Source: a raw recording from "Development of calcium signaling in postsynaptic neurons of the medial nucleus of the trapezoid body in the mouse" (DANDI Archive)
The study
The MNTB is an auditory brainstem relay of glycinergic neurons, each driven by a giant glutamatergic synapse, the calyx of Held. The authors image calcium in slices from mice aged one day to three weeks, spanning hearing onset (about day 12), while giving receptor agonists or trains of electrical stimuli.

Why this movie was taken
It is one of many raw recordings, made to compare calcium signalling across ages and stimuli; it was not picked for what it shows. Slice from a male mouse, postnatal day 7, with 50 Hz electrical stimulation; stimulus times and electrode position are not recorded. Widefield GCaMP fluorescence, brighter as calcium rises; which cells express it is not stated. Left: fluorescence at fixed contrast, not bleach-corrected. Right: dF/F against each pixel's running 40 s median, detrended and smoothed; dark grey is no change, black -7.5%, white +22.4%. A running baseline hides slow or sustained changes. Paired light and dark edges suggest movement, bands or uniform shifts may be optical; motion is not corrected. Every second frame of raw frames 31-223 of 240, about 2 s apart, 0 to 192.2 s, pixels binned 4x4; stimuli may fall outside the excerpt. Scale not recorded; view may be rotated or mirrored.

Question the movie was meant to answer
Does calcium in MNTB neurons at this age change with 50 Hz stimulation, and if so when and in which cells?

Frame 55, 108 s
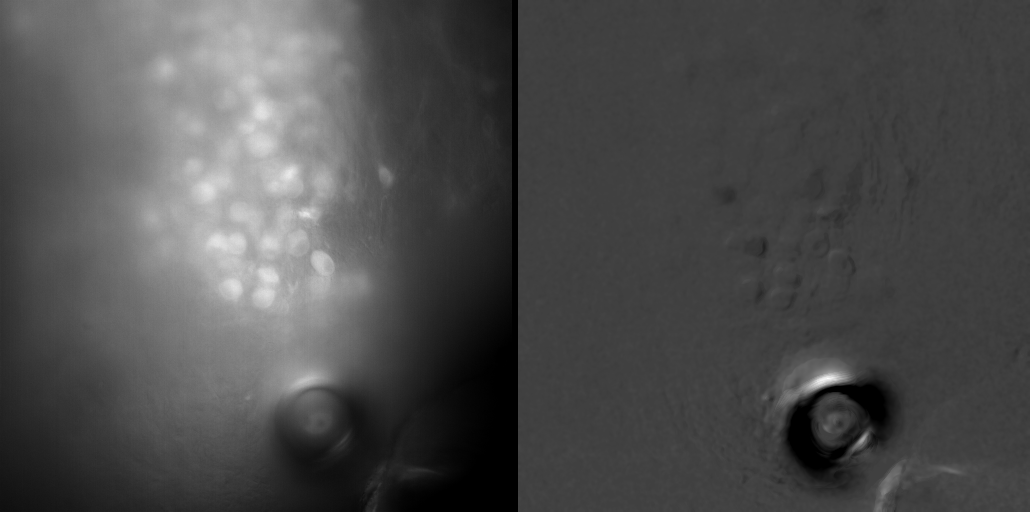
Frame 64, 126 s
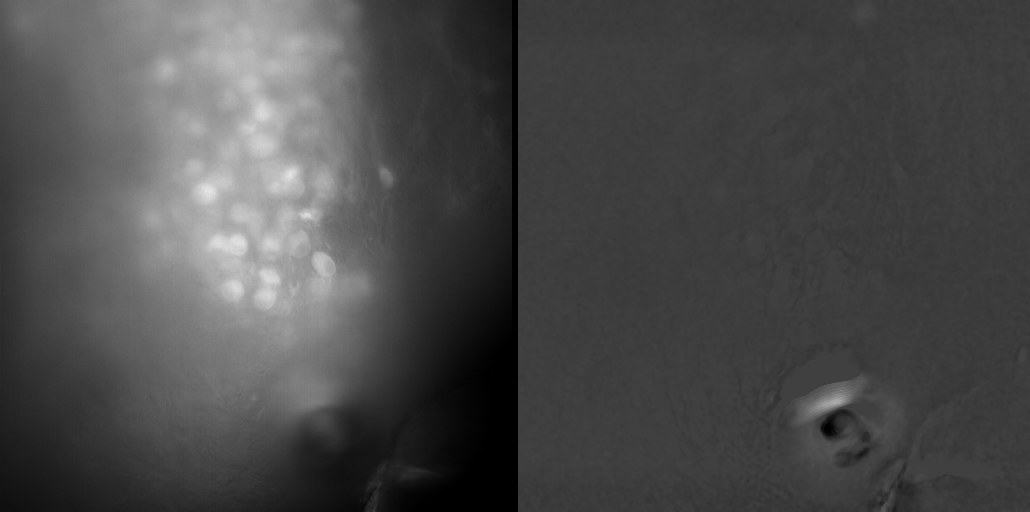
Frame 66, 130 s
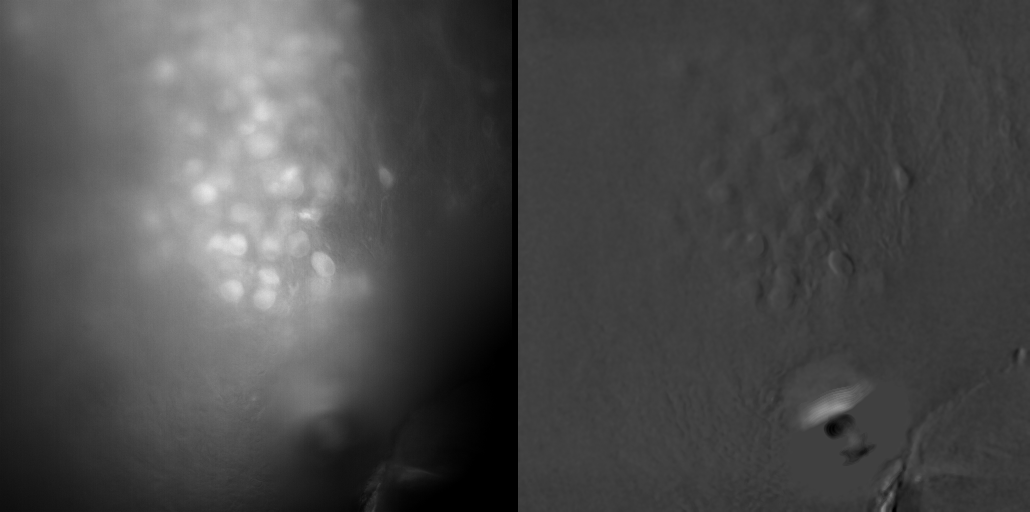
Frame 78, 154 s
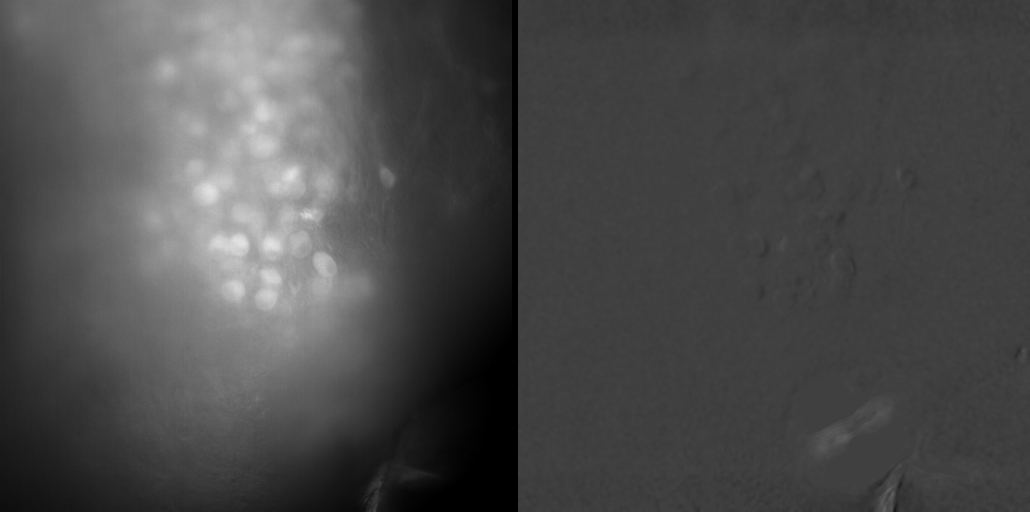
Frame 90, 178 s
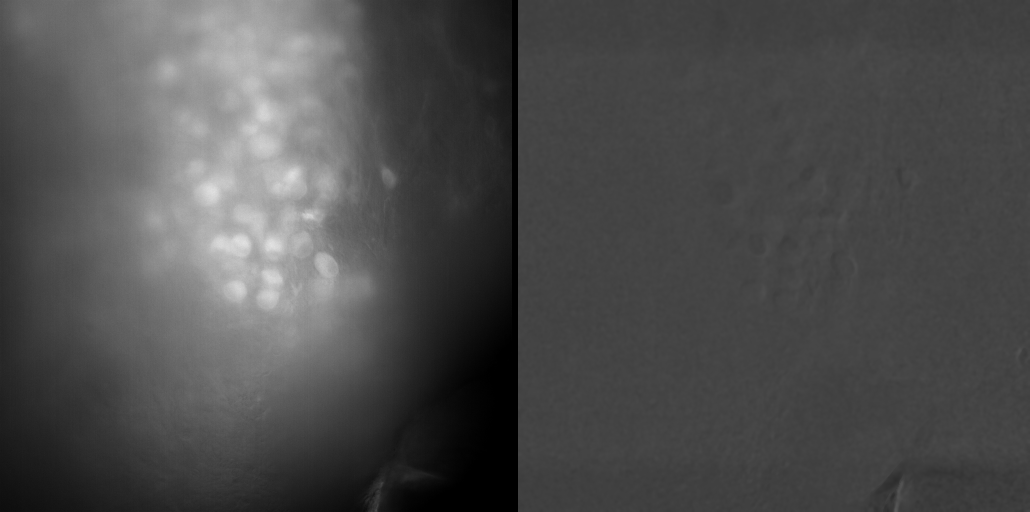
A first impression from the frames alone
Slow calcium elevations appear one after another in a small neighbourhood of neurons after the group response. From the raw-signal readings in the notes: onsets near 106, 114, 132 and 166 s, each elevation lasting tens of seconds, with one cell falling while its neighbour rises. Seen: even, soma-sized dark discs in dF/F near 114 s and again from 184 s, unlike one-sided movement rims. Inference: these are individual calcium events, perhaps from prolonged firing, metabotropic signalling, store release or a local diffusible signal. The sequence looks local but is only four cells, so spread is not shown. These cells are mostly sharply focused, perhaps near the cut surface, so calcium dysregulation in stressed neurons is a real rival.

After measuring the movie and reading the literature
Single MNTB neurons slowly brighten, out of step
In brain slices from week-old mice, a few individual sound-relay neurons slowly brighten by a few percent over tens of seconds, each at its own time, some after an electrical train and some before any visible response, so whether the train causes it is not known.

MNTB neurons are relays built for speed, so a cell that brightens over half a minute, well after the stimulus, deserves a check. The first reader saw four neighbours do this in turn after a 50 Hz train.

What would decide the cause could not be run: never-stimulated slices, TTX, receptor block, store depletion, a calcium-insensitive channel, a viability dye. An equal-window count of rises before and after the train was run; it did not show an increase (0 vs 2 of 54 somata, p=0.50), but is strict and missed some cells.

The observation holds. After registration, with fixed baseline and local-ring subtraction, 4 of 4 named somata rise by 3.5-4.8% of total fluorescence, starting at about 108, 116 and 134 s, the last with half-rise at 174 s. Each change is a filled disc while adjacent somata decline, so motion, focus, the running baseline and frame skipping do not explain these four. Two weaker, distant cells (1.8-1.9%) were missed by the reader.

The interpretation holds in part. Individual calcium events is the likely reading. That they belong 'after the group response' is weak: one cell in this movie was already rising about 20 s earlier; in the same animal's 100 Hz movie 2 somata rise before and 6 after; in another P7 slice 8 rise without a preceding synchronous response. Counts against my reading: hand counts are higher after both trains, a third P7 slice gave 0 of 58, and P21 gave 0 of 120. Earlier trains may also have been given, since a 10 Hz movie is in the session file, so 'spontaneous' is not shown. The finding covers a few cells in three P7 movies from two subject ids.

'Local sequence' is weak too: p=0.003 for the four chosen cells, p=0.22 for all six, and no relation between distance and onset difference. Six hand-picked cells in the 100 Hz movie did cluster (p=0.026). The gas bubble that appears with the train is an unlikely cause.

Best account, 0.55: ongoing asynchronous slow calcium rises in a minority of immature neurons, with train after-effects (0.3) and cell stress unresolved. The paper averages 8-12 cells per recording, so such events would vanish; I found no mention of them. The nearest known paper opened, PMC3893197, reports slow store-driven transients up to 200 s in striatal cells. Only the cell type, age and sensor are left as new. The practical use is a caution: response areas measured until return to baseline may include activity the train did not evoke.

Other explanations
1. Triggered by the imaged train or by an earlier one (delayed mGluR, store release, after-discharge), 0.3. For: 6 vs 1 and 6 vs 2 by hand; earlier trains possible. Against: rises before the imaged train and without a visible preceding response; strict counts not different.

2. Stress or damage near the cut surface, or light stress, 0.3 as a contributor to either account (overlaps). For: L in main and (196,94) in rec_16244190 do not recover within the clip. Against: B, PR and C partly recover (20%, 34%, 62% of the rise left at the end); two responders, E and F, lie in the blurred field. No viability data.

3. Local diffusible or gap-junction spread, 0.05. For: p=0.003 for four cells and p=0.026 for six hand-picked cells in rec_16244205, both post hoc. Against: p=0.22 for all six in main; no onset-distance relation.

4. Electrode gas bubble, below 0.05. For: appears with the response. Against: 6 responders lie 169-369 px away, order unrelated to distance (rho=0.26, p=0.62), nearer somata c1 and c5 do not rise, and rises occur before it and in another slice.

5. Motion, focus, bleaching or processing, below 0.05 for the strong rises (B, PR, C, D). Against: filled discs next to declining cells; shifts of about 1-2.5 px corrected. For the weak ones (E, F, L, below 2.5%) focus change is less well excluded.

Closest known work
Nearest: PMC3893197 (opened, passages): slow calcium transients in striatal putative neurons and astrocytes in slices (P10-28), lasting up to about 200 s, rate not blocked by TTX, dependent on IP3-receptor store release and mGluR. Same: slow single-cell events in acute slice. Differs: striatum, dye, mechanism tested, truly unstimulated. What is left as new here is only the cell type, age and sensor.

PMC2835761 (opened, passages): 10-100 s calcium events in suprachiasmatic slices, attributed to BAPTA-based dyes and rare (<3%) with a protein indicator. A caution; the sensor here is a protein.

PMC13679670 (source, opened): averaged P7 calcium responses; DHPG evokes calcium at P7. Does not report these events.

Hear Res 2023 (108822), group I mGluR-triggered patterned transmission in MNTB: seen only in the source's reference list; the id I tried, PMC10337086, opened an unrelated paper. PMC7480245 not in the collection, not read.

PMC13197447 (search abstract only): asynchronous release at non-calyceal inputs to MNTB neurons; not slow calcium plateaus.

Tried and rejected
Motion or focus for the strong cells: rejected by registration, disc shape and quadrants. Bubble distance and ordered spread: no relation. Equal-window test of more rises after the train: not significant in any movie; it is strict and underpowered. Early rises in rec_16244205 discarded because of drift and a 24-30 s dip. In rec_16244190 it cannot be told whether a train was effective: no sharp step near 120 s, slow field rise of about 1.5% peaking near 158 s. P14 movie rejected for motion. First registration script failed. The right panel's running 40 s median distorts these events: its dark discs at 114 s and after 184 s are partly the baseline catching up (inference), so only the left panel was measured. That panel is 8-bit, binned 4x4, every second frame, from one widefield plane; skipped frames and the excerpt do not create rises of tens of seconds but hide what came before raw frame 31 and after 223, and light from out-of-focus cells lowers the percentages.

